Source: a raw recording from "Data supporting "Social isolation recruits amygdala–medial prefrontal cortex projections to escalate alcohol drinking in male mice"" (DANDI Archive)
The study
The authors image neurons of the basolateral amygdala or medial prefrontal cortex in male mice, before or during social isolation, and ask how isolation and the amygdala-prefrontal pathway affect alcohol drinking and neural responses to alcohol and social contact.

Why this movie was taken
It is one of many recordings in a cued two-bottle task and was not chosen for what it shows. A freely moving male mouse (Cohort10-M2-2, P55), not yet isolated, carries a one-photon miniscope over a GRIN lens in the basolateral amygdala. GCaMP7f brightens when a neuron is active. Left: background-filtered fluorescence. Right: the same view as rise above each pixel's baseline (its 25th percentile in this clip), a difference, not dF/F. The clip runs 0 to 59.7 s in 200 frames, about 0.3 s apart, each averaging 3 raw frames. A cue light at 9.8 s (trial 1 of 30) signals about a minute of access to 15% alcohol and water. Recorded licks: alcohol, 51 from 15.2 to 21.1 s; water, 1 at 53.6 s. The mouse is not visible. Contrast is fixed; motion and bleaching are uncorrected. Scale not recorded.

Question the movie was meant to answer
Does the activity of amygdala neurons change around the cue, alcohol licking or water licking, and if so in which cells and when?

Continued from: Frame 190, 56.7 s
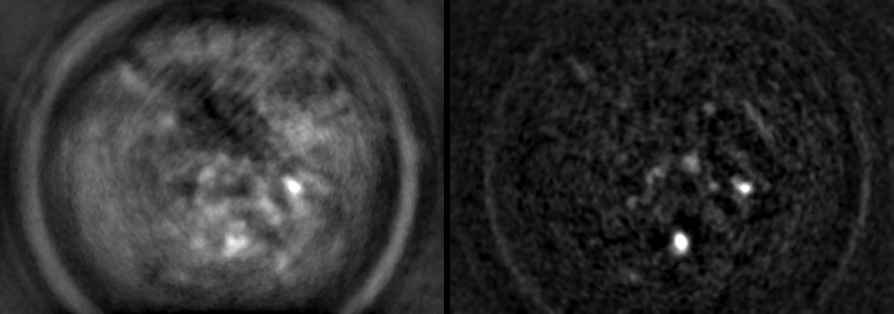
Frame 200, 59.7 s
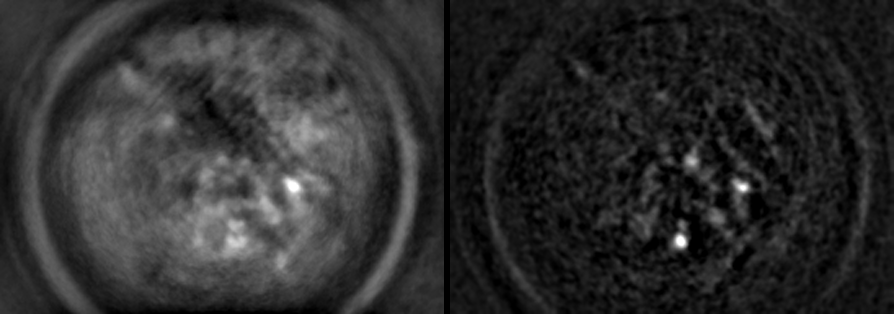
The cue-period responder stays strongly loaded with calcium to the end of the clip. Its signal drops by about a fifth within the first second after its peak, then levels off at roughly 70-80% of peak from 57.3 to 59.7 s, so it is probably still adding spikes rather than only clearing one burst. The dark patch beside it should not be read as inhibition of a neighbour, because displacement or background filtering around a bright soma could produce it.

The side cell dims modestly, while the dark-band patch stays weakly raised. Its sharpening at 59.7 s and a faint return of the original neuron in the last two frames come with tissue movement, so neither is secure.

Across this trial, small, changing subsets of neurons fired before, during and between events. The best cue candidate also fired just after the alcohol bout, near 46 s and near 56 s, so it is not selective for the light. A staggered group became active as the alcohol bout ended, no clear onset followed the first licks, and no persistent immediate response followed the water lick. Repeated trials are needed to separate coding from chance.

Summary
Basolateral amygdala neurons fire sparsely. Spikes admit calcium, GCaMP7f brightens, and the signal fades as calcium is cleared. Here, small, changing subsets fired without visible network-wide recruitment. Before the cue, one cluster neuron held high calcium from 0 s, and others near the dark, probably vascular, band and at the cluster's far edge joined in.

After the 9.8 s light, two adjoining neurons beside the first rose by 10.2-10.8 s, with a weaker cell at the cluster's side. The stronger, the cue-period responder, had already lost over half its signal before licking began at 15.2 s. At 19.5-21.6 s, as the alcohol bout ended, five neurons switched on one after another, including the responder, which fired again within half a second of the last lick. A mid-cluster neuron rose at 24.6 and 28.5 s and again at 42-43 s. The original neuron fired again at 35 s, and the responder's neighbour at 37-38 s. The responder fired without a cue at 45.5 s and about 2 s after the water lick. The bright side cell fired at 35-37 s and from 48 s. Tissue movement imitated or obscured other activity.

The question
The movie answers partly: individual cells change during the trial, but one presentation cannot link them securely to events. Four of about 40 signal onsets in 18 hand-picked spots fell in the 1.5 s after the light; an average window held one, and about 6% of windows held as many. The best cue candidates are therefore the adjoining pair rising from 10.2 to 10.8 s, but approach or chance could also explain them, and both fired again with no cue. The first 4 s of alcohol licking brought no clear onset. The end of the bout, from 19.5 to 21.6 s, brought five. No persistent immediate response follows the water lick at 53.6 s, though movement at 54.3 s could hide a brief one. The responder's burst from 55.8 s is late. Strong firing at 0, 29.7, 35 and 43 s shows that event-independent activity is common.

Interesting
1. Several neurons fired repeatedly: the responder four times (10.5, 21.5, 45.5 and 56 s), the original neuron from 0 s and at 35 s, the mid-cluster neuron before 30 s and at 42-43 s, and the far-edge neuron near 3, 25, 33 and 46 s. The trial therefore reuses a few active cells rather than recruiting new ones at each event. Recurring behaviour, internal state or spontaneous firing could drive this. I am confident of the shared positions after movement correction, but not of the cause. Formal cell extraction over the session with synchronised video would test it.

2. Most transients here took about 3-6 s to halve, against about 0.3 s for GCaMP7f after a brief visual stimulus in another preparation (PMC10060165), and 1-5 s was common in two other mice of this study. Tapering spike trains would explain this and could carry expectation or arousal across the trial, but slow calcium clearance, out-of-focus signal and overlapping cells are alternatives. Because the slow decay is shared by most cells, long elevation alone is not evidence of persistent coding. Electrophysiology with calcium imaging would help.

3. Onsets clustered as the alcohol bout ended, not at its start. A signal for accumulated taste, stopping or leaving the spout could produce this; so could chance, and I noticed the cluster only after looking, so confidence is low. Aligning corrected traces to first and last lick over all 30 trials, with shuffled event times, would test it; projection-specific labelling could show whether the cells target prefrontal cortex.

